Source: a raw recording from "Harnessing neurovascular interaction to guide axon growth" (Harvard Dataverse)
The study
The authors grow microvessels from human brain endothelial cells and pericytes in collagen/hyaluronan hydrogels inside microfluidic devices, with or without interstitial flow, for use in spinal cord repair. This assay tests their barrier function; no neurons or axons are described in it.

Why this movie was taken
It is one of several stage positions recorded from devices in the barrier assay, not a field chosen for what it shows; it need not contain a lumen. 4-kDa FITC-dextran is perfused through the gel, outside the vessels. The file name indicates static culture (no flow during growth) and names no thrombin, the barrier-disrupting agent used in other recordings. Day 5 per the paper. Live, single confocal plane, one 488 nm channel in grey: GFP pericytes and dextran share it; endothelial cells (hCMEC/D3) are unlabelled. Anything excluding dye would look dark against it. 59 frames, 61.1 s apart, 0 to 59.0 min; 0.82 µm/pixel. Perfusion onset and pump rate are unrecorded. Fixed contrast, gamma 0.7, smoothed and shrunk; not registered, so gel or focus drift can move cells or take them out of the plane. Brightness is not comparable between movies.

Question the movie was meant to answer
How does dextran fluorescence change over time in the gel, and does it differ inside any vessel lumens in the plane?

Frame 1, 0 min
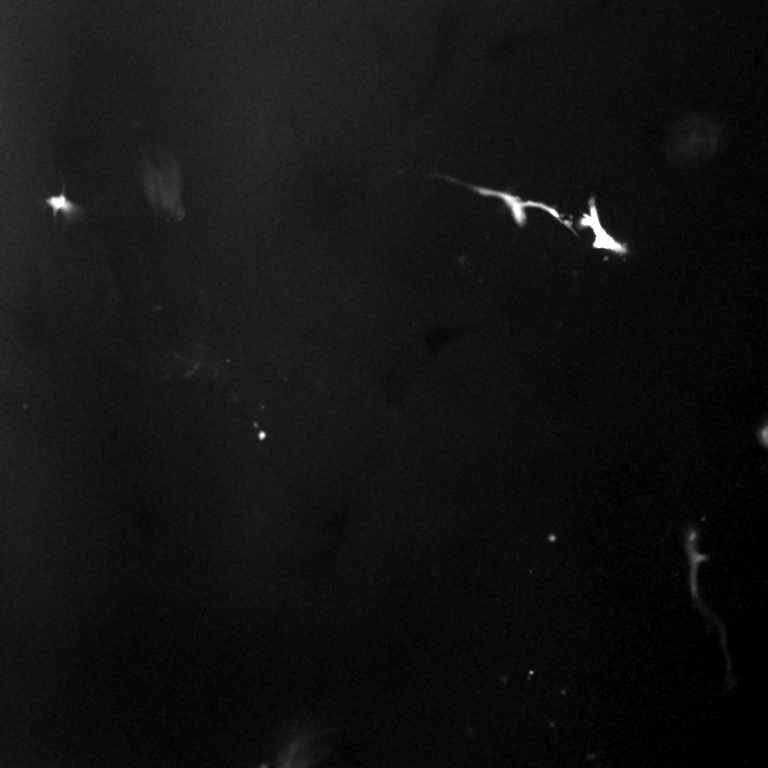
Brain endothelial cells and GFP-expressing pericytes share this collagen/hyaluronan gel, where they were cultured to assemble into microvessels. In brain capillaries, endothelial tight junctions restrict passage between cells, and pericytes on the outer wall help stabilise that barrier. The assay challenges it from outside: a 4-kDa dextran, only a few nanometres across, should move easily through the hydrated matrix, so a sealed lumen would stay darker than the gel while a leaky one would fill. Free diffusion over several hundred micrometres would take roughly tens of minutes, and pumping could shorten that.

At this point the gel holds little detectable tracer. A weak haze is stronger on the side near the compact, star-shaped pericyte and fades toward the elongated pericytes opposite, perhaps an early dextran gradient, although uneven illumination could look the same. The pericytes are sparse. Some extend thin, branched processes through the matrix, a shape suited to contacting vessels or gel fibres, but none outlines a tube; blurred fans are probably cells outside the plane. The small bright dots may be cell fragments. A small dark patch in mid-gel and faint dark streaks could be unlabelled endothelial cells or lumens excluding dye, but with so little tracer, neither a vessel nor its barrier can be judged yet.

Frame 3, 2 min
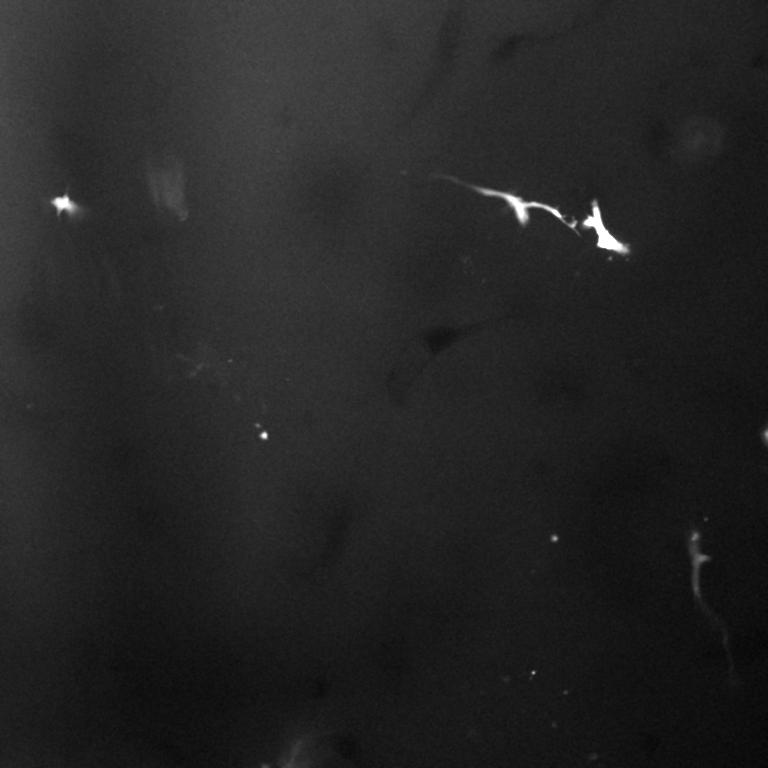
Dextran is entering the matrix: the gel brightens steadily at each minute, while pericyte GFP stays much the same. The rise is strongest on the star-shaped pericyte's side, so the early haze probably was largely incoming tracer, although uneven illumination may still add to the gradient. Even the far gel gains signal within two minutes, whereas free diffusion would carry most 4-kDa molecules only one or two hundred micrometres. Pressure-driven flow, or entry from above or below the plane, probably contributes.

As tracer surrounds them, unlabelled structures emerge by exclusion. The mid-gel patch is now a dark body with a tapering process on one side and a curved, fainter arm on the other, probably an endothelial cell or small cluster. Intact plasma membranes keep dextran out of cytoplasm, so this darkness alone does not demonstrate a lumen or tight junctions. The pericytes keep their shapes and shift together, indicating drift rather than migration.

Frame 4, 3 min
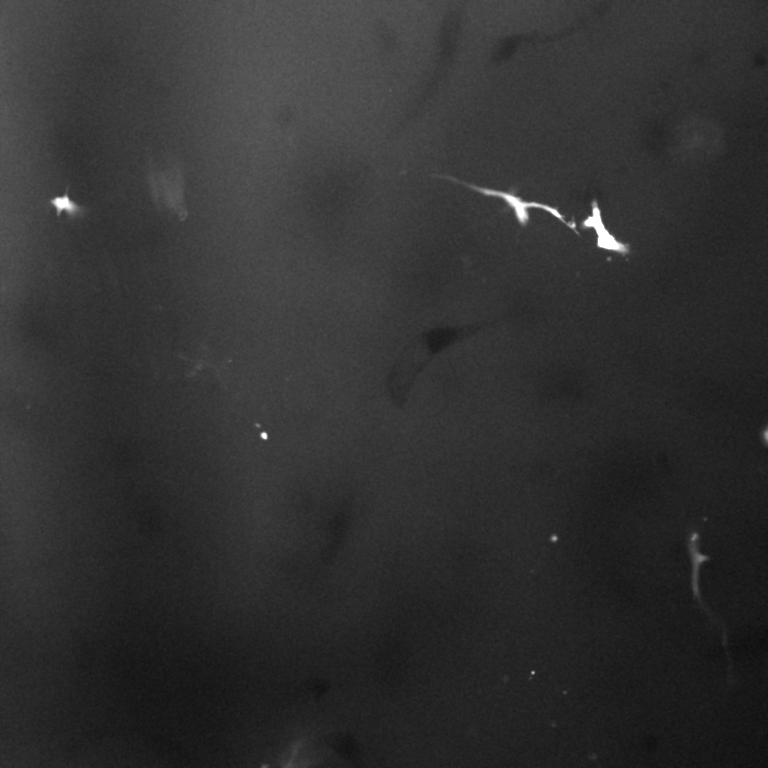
Dextran keeps loading the matrix, and the gel brightens again within a minute, including around the far pericytes. The side near the star-shaped pericyte still leads, so the tracer has not equilibrated.

The rising background exposes more unlabelled, probably endothelial, cells: a body with a long, thin process and a broader streak at the gel's upper margin, plus small rounded patches that may be cells cut near their ends. They appear scattered or spindle-shaped rather than joined into a continuous tube.

The mid-gel cell remains dark, as expected if its membrane is intact. Its curved arm now resolves into two darker edges around a strip close to gel brightness. That strip could be matrix between two processes, a thin part of the cell with gel above and below, or a small space already reached by dextran; one plane cannot separate these, so no sealed lumen is established. The pericytes show no clear remodelling.

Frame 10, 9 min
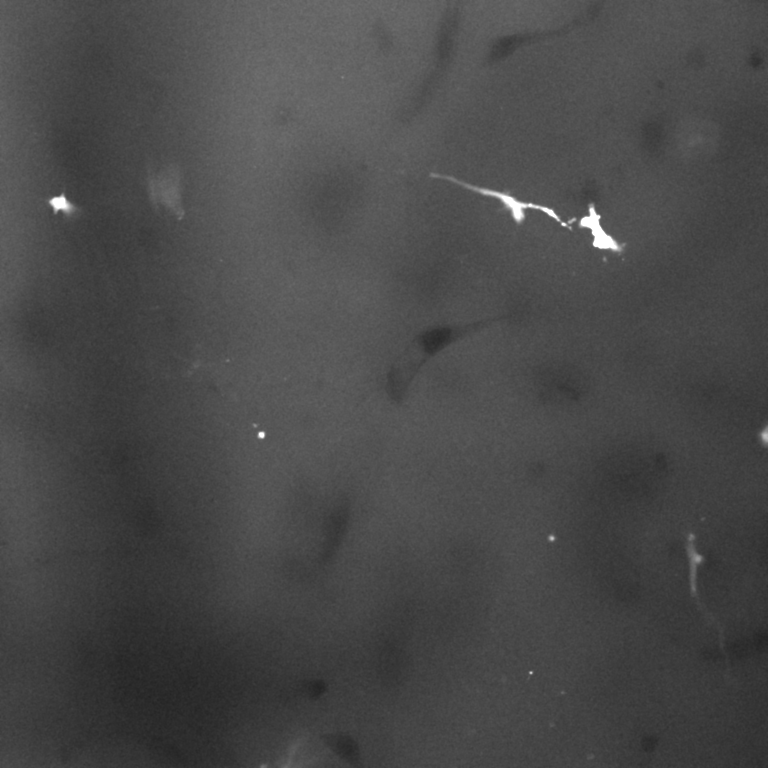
Dextran continues to fill the matrix, but in two phases. It loads fast until about 4 min, then the gain per minute drops within two frames to roughly a quarter and stays near that slower pace. The whole field slides back by about 2 µm toward the star-shaped pericyte as the fast phase ends. A change in driving pressure would explain both, although the pump record is missing. The slow phase is a steady climb, not an approach to a plateau. The gel around the lower elongated pericyte gains about as much as mid-gel and rises from roughly a third to nearly 60% of its level, so the gradient is flattening but still steep.

The star-shaped pericyte lies in a broad band that stays dimmer than the gel on both sides, yet that band loads as early, relative to its own later level, as its surroundings. This timing, the band's diffuse edges and the sharply focused pericyte within it suggest shading from outside the plane rather than a lumen.

More unlabelled, probably endothelial, cells stand out by exclusion, including a streak beside the lower elongated pericyte. They mostly look separate and spindle-shaped. The strip in the mid-gel cell's curved arm brightens with the gel, giving no evidence of a sealed lumen. The slight shared shift and small focus changes can explain the pericytes' altered outlines.

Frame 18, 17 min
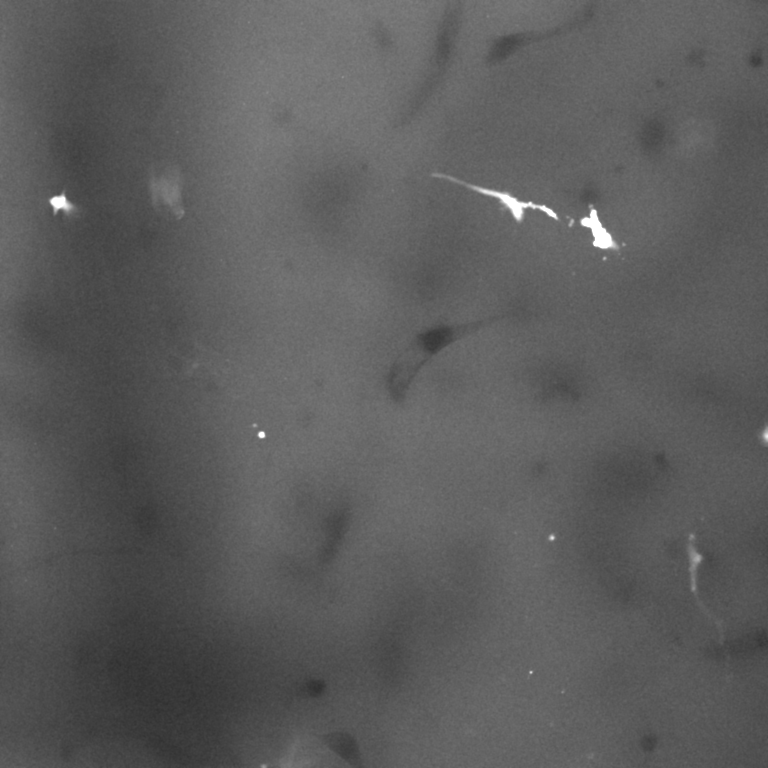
Dextran is still loading the matrix at a steady rate: the gel's signal rises by more than 40% over these eight minutes, and by about 70% around the lower elongated pericyte, where it started lower. That gel now reaches roughly three quarters of the mid-gel level. The tracer is still evening out and shows no plateau. The dim band around the star-shaped pericyte brightens in proportion but stays dimmer. A 4-kDa dextran should diffuse across a gap that wide in minutes, which favours out-of-plane shading over a real shortage of tracer.

The unlabelled, probably endothelial, cells keep nearly the same darkness relative to the gel as the gel brightens, so their membranes probably still exclude dextran. The strip within the mid-gel cell's arm brightens with the gel, again giving no sign of a sealed lumen.

Two cells pull in processes. The brightest pericyte's branch toward the neighbouring compact body thins into separate specks and its tip draws back about 11 µm, most of it after 11 min, while the compact body loses its finer projections. The upper spindle-shaped cell's process end retreats by about 6 µm. Neighbouring cells keep their contrast, so local retraction is more likely than a focus shift. The specks left behind could be fragments of the process or beads on a bridge too thin to see; whether stress or ordinary remodelling drives this is unknown.

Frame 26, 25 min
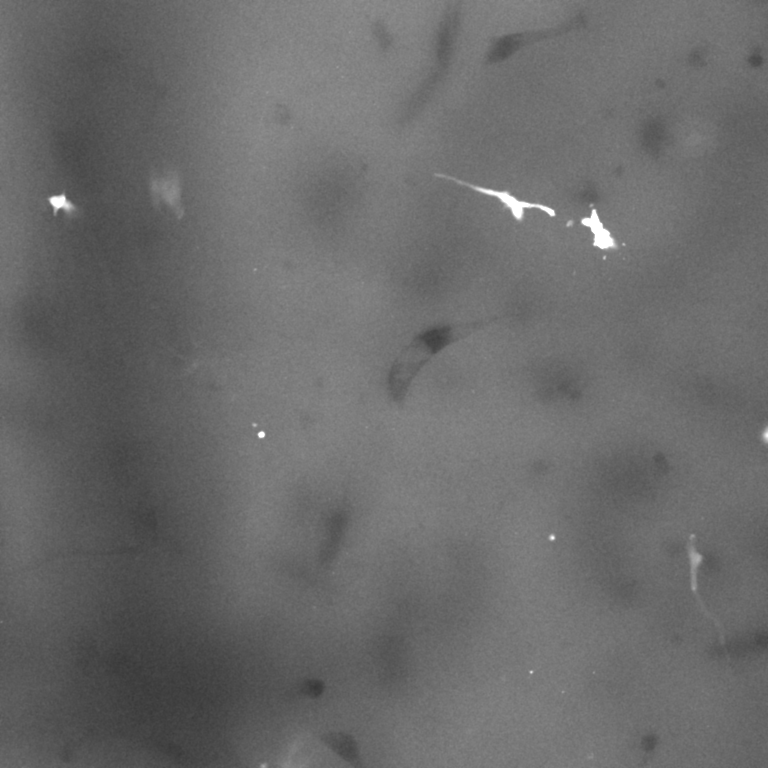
Dextran is still accumulating, so tracer supply still exceeds loss: the gel gains roughly another 25% over these eight minutes, and about 35% around the lower elongated pericyte. The pace has eased only slightly and the matrix is not at a plateau. The dim band beside the star-shaped pericyte brightens in step without catching up, further support for shading rather than delayed diffusion.

The unlabelled, probably endothelial, cells still exclude tracer, but one keeps changing shape. In the upper spindle-shaped cell, the blunt end of the process draws back about another 8 µm while the body stays put, at roughly 1 µm/min. Steady movement of the same end past a stationary body suggests retraction or bending rather than gel drift. The mid-gel cell's curved arm looks a little broader; its inner strip is only about 5–10% dimmer than the gel and brightens with it, so there is no evidence of a protected lumen.

The bright pericyte's beaded branch becomes smooth, shortens by only 2–3 µm and then holds, and its gap to the compact body persists with a few specks in it. Retraction has therefore slowed almost to a stop here, which fits limited remodelling better than progressive collapse, although focus could contribute.

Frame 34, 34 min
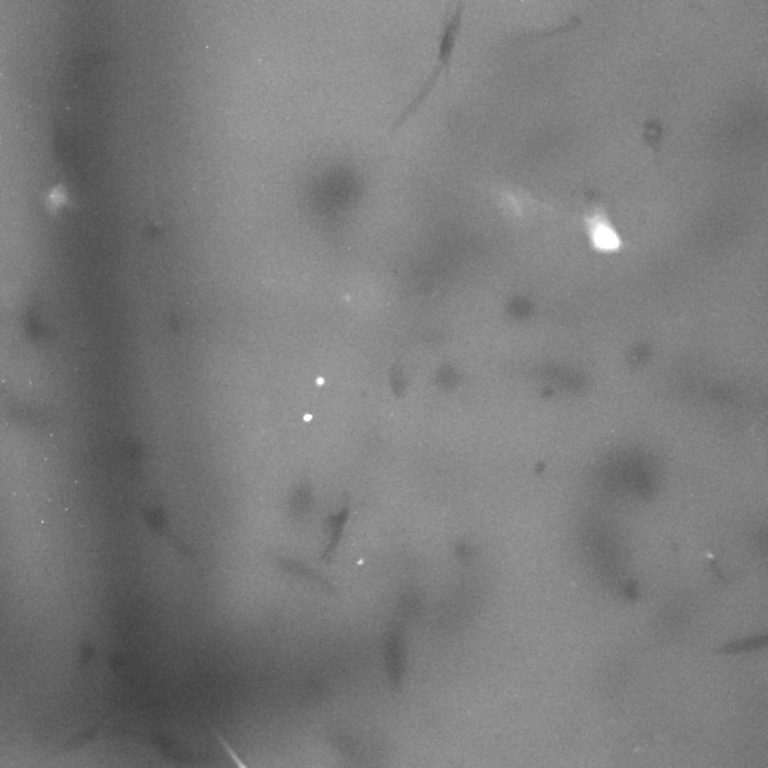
The movie is now sampling a different depth of the gel: between 27 and 29 minutes, nearly all the cells change at once with hardly any sideways movement, so this is a focus jump rather than a cell response. The pericytes blur, and their apparent loss of branches at the jump is not retraction. The gel's roughly 10% step in brightness cannot be read as a burst of dextran entry. Within the new plane the gel gains another 10% in five minutes, a rate similar to that just before the jump, so loading continues.

The new depth gives some 3D information. The mid-gel cell leaves only the tip of its arm, so its body lies mostly at the earlier depth. The upper spindle cell's body drops out, but its process end appears where it had just withdrawn to and creeps back a few micrometres more. Its earlier retraction was therefore probably real, not a product of focus.

Other unlabelled, probably endothelial, spindles sharpen, still dark and separate. Near the lower elongated pericyte, a larger C-shaped dark body, about 120 µm long, becomes clearer. It could be a curved cell cluster or cord lying partly out of plane; its open side is as bright as the gel, so it encloses no excluded space here. One small dark ring has a centre roughly 10% dimmer than the gel, which could be a rounded cell or a tiny space; blur from its wall explains this, so no dye-excluding lumen is shown.

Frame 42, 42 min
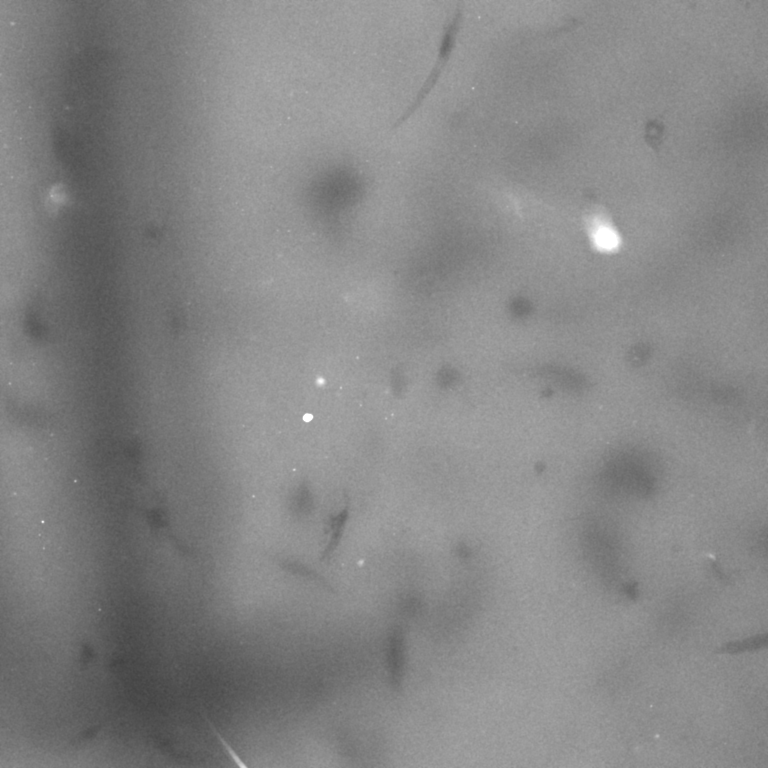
Dextran is still accumulating: the gel's signal rises by about 12% over these eight minutes. That is roughly a third of the average pace in the first nine minutes, but barely slower than just after the focus jump, so supply still exceeds loss and no steady load has been reached. The gel near the lower elongated pericyte gains fastest, so the remaining gradient keeps flattening.

The unlabelled, probably endothelial, spindles keep their positions and remain darker than the gel. Their plasma membranes probably still exclude dextran after tens of minutes of exposure, but this does not test tight junctions. The C-shaped body also keeps its contrast and does not fill. The ring-shaped structure's centre stays a little dimmer than the gel and brightens with it, so it shows no protected space. The upper spindle cell's process end has stopped withdrawing. The cells have not joined into a tube.

The star-shaped pericyte and a blurred neighbour of the bright pericyte fade, while the remnant of the lower elongated pericyte holds steady. Unequal changes in stationary cells fit slow focus drift better than a general GFP loss. The dim L-shaped band brightens with the gel without catching up, still favouring shading from outside the plane.

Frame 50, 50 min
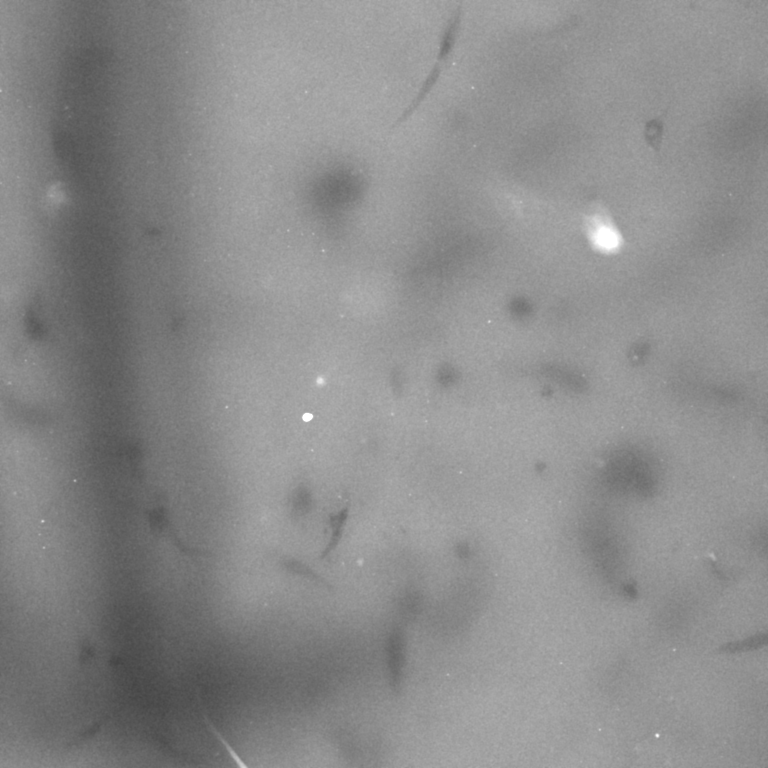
The matrix is still taking up dextran, more slowly than before: the gel gains about 7% over these eight minutes, so supply still outpaces loss. Small bright specks show that fluid is moving too. From minute to minute most of the mobile ones travel the same way, away from the dim band toward the bright pericyte's side, typically at about 0.3 µm/s, while cells stay in place. Random diffusion would not give one direction, so flow through the gel probably still carries tracer. The unlabelled, probably endothelial, cells and the C-shaped body remain dark, again consistent with intact plasma membranes, and the dim L-shaped band still does not fill.

A few of these cells show finer detail. The upper spindle has a pale notch between its body and lower process that has been deepening gradually, which could be local thinning, a bend out of the plane, or a boundary between two cells lying end to end. The ring-shaped structure now shows tapered tips at both ends, favouring a small spindle-shaped cell over a vessel cross-section; its pale centre could be a thin region or a vacuole. With bodies stationary and the star-shaped pericyte blurring further, slow focus drift explains these changes at least as well as shape change. No tube or dye-excluding lumen appears.

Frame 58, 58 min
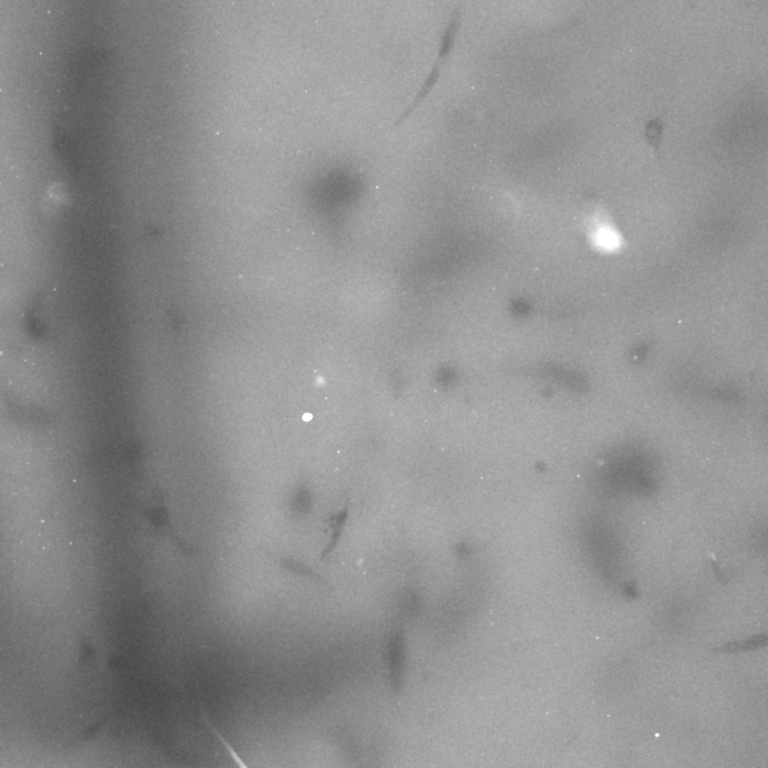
Dextran is still creeping up: the gel gains about 5% over these eight minutes, small but steady and well above frame-to-frame flicker. The rate has roughly halved since 34–42 min, so the matrix is approaching a steady load without having reached one. The unlabelled, probably endothelial, cells stay darker than the gel and keep their positions, again consistent with intact membranes.

The process of the cell beside the dim band is unchanged, and the upper spindle's pale notch persists while its body slowly loses contrast and its lower part gains it. A slow tilt through the focal plane fits this better than a brief flicker, though thinning between the two parts is possible. Many tiny bright specks change place between frames while a few stay put. The moving ones keep drifting in one direction, mostly at 0.1–0.45 µm/s, so some are probably dye aggregates or debris carried by fluid through the gel's pores.

Over the hour, dextran loaded the gel quickly for about four minutes and then ever more slowly. This field shows no identifiable lumen to compare with the gel, so endothelial barrier function remains untested here.

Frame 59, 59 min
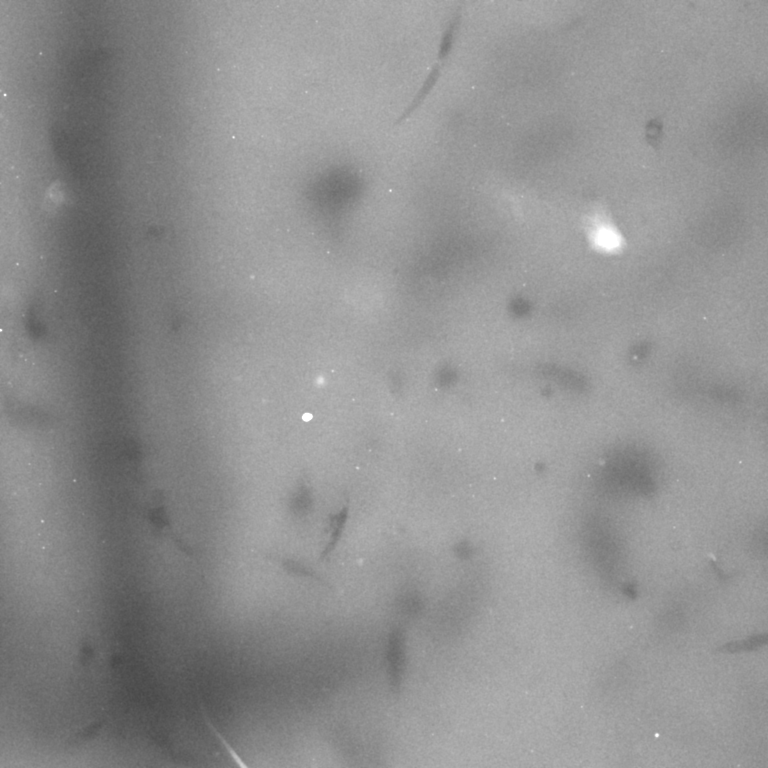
The gel gains about 1% over this last minute, in line with its slow climb, so it ends close to a steady dextran load but not clearly at a plateau. The unlabelled, probably endothelial, cells stay dark and in place, and the upper spindle's pale notch is unchanged.

The specks are more informative. About twenty can be paired between the two frames, and they shift the same way, away from the dim band and toward the bright pericyte's side, by roughly 8–29 µm, while the cells and about a dozen specks stay put. Few pairings point the other way. A shared direction fits slow fluid flow of around 0.15–0.5 µm/s carrying particles through the gel; random diffusion would scatter them in all directions. One-minute sampling makes single matches uncertain but not the overall bias. Interstitial flow in healthy tissue has been reported at about 0.6 µm/s on average, below 2 µm/s (rabbit ear, cited in PMC7295764), so this is a plausible speed. Perfusion pressure therefore probably still drives interstitial flow here even though the culture was grown static, supporting the convective contribution suspected early on. With no lumen in this plane, the barrier comparison cannot be made.

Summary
Brain endothelial cells and GFP pericytes share a porous gel, and dextran perfused outside any vessels tests for a barrier. A sealed lumen should stay darker than the gel. Tracer loaded the matrix fast for about 4 min, arriving from the star-shaped pericyte's side, then climbed at a much slower, gently declining rate. The break coincided with the field sliding back about 2 µm, so a pressure change is likely. The brightness step between 27 and 29 min was a focus jump, so it cannot be read as dextran entry. At the new depth the gel kept gaining: about 12% from 34 to 42 min and 5% from 50 to 58 min. It was approaching a steady load at the end but had not reached it. Specks drifting in one direction show that fluid was probably flowing through the gel as well.

The rising tracer revealed unlabelled, probably endothelial, cells that excluded it, as intact plasma membranes would. Most were separate and spindle-shaped, apart from one C-shaped body that may be a cluster or cord, and no continuous tube appeared in either plane. The pericytes were sparse and outlined no vessel. Branches lost at the focus jump were not retraction, but before it one pericyte branch and one spindle cell's process probably did withdraw.

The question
Partly answered. Gel fluorescence rises steeply to about 4 min, then ever more slowly: 0, 4, 9 and 25 min show the rise in roughly one plane, and 34, 50 and 59 min show it continuing at another depth without a clear plateau. The gel farthest from the entry side lags, reaching about a third of mid-gel brightness at 3 min and over 90% by 50 min. The focus jump prevents a single quantitative curve.

The lumen comparison is not answered. No lumen can be identified. The dark spindles are probably cell bodies. The strip within the mid-gel cell (9 and 25 min) and the ring's centre (50 and 58 min) are only about 5–10% dimmer than the gel and brighten with it, which blur from their dark edges can explain. The dim L-shaped band stays darker but brightens nearly in proportion, and its diffuse edges favour out-of-plane shading. This field supports neither an intact nor a leaky endothelial barrier.

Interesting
1. From about 36 min to the end, most mobile specks moved in one direction, at a median near 0.3 µm/s. This is probably interstitial flow during the assay, even in statically grown gel. Confidence is high for the shared direction and moderate for flow as the cause. Tracking beads at one-second intervals with the pump on and off would test it.

2. Between about 11 and 19 min a pericyte branch withdrew by some 12 µm and broke into specks, and from 9 to about 34 min the upper spindle cell's process end drew back by roughly 20 µm at close to 1 µm/min. Neighbouring cells kept their contrast before the focus jump, so these are probably real. They could be ordinary remodelling or a response to perfusion or imaging. Confidence is moderate. Z-stacks with the pump and laser varied separately would test it.

3. The mid-gel cell encloses a pale strip, and a small spindle near the bright pericyte has a pale centre. In other endothelial cultures, intracellular vacuoles fuse to form the lumen (PMC5598984), so these could be early spaces, but thin cytoplasm or gel between processes is as likely. The C-shaped body and the L-shaped band also lie partly out of plane, so a larger dye-excluding structure is not ruled out. Confidence is low. Deep z-stacks with membrane and CD31 labels and transmitted light would separate these.

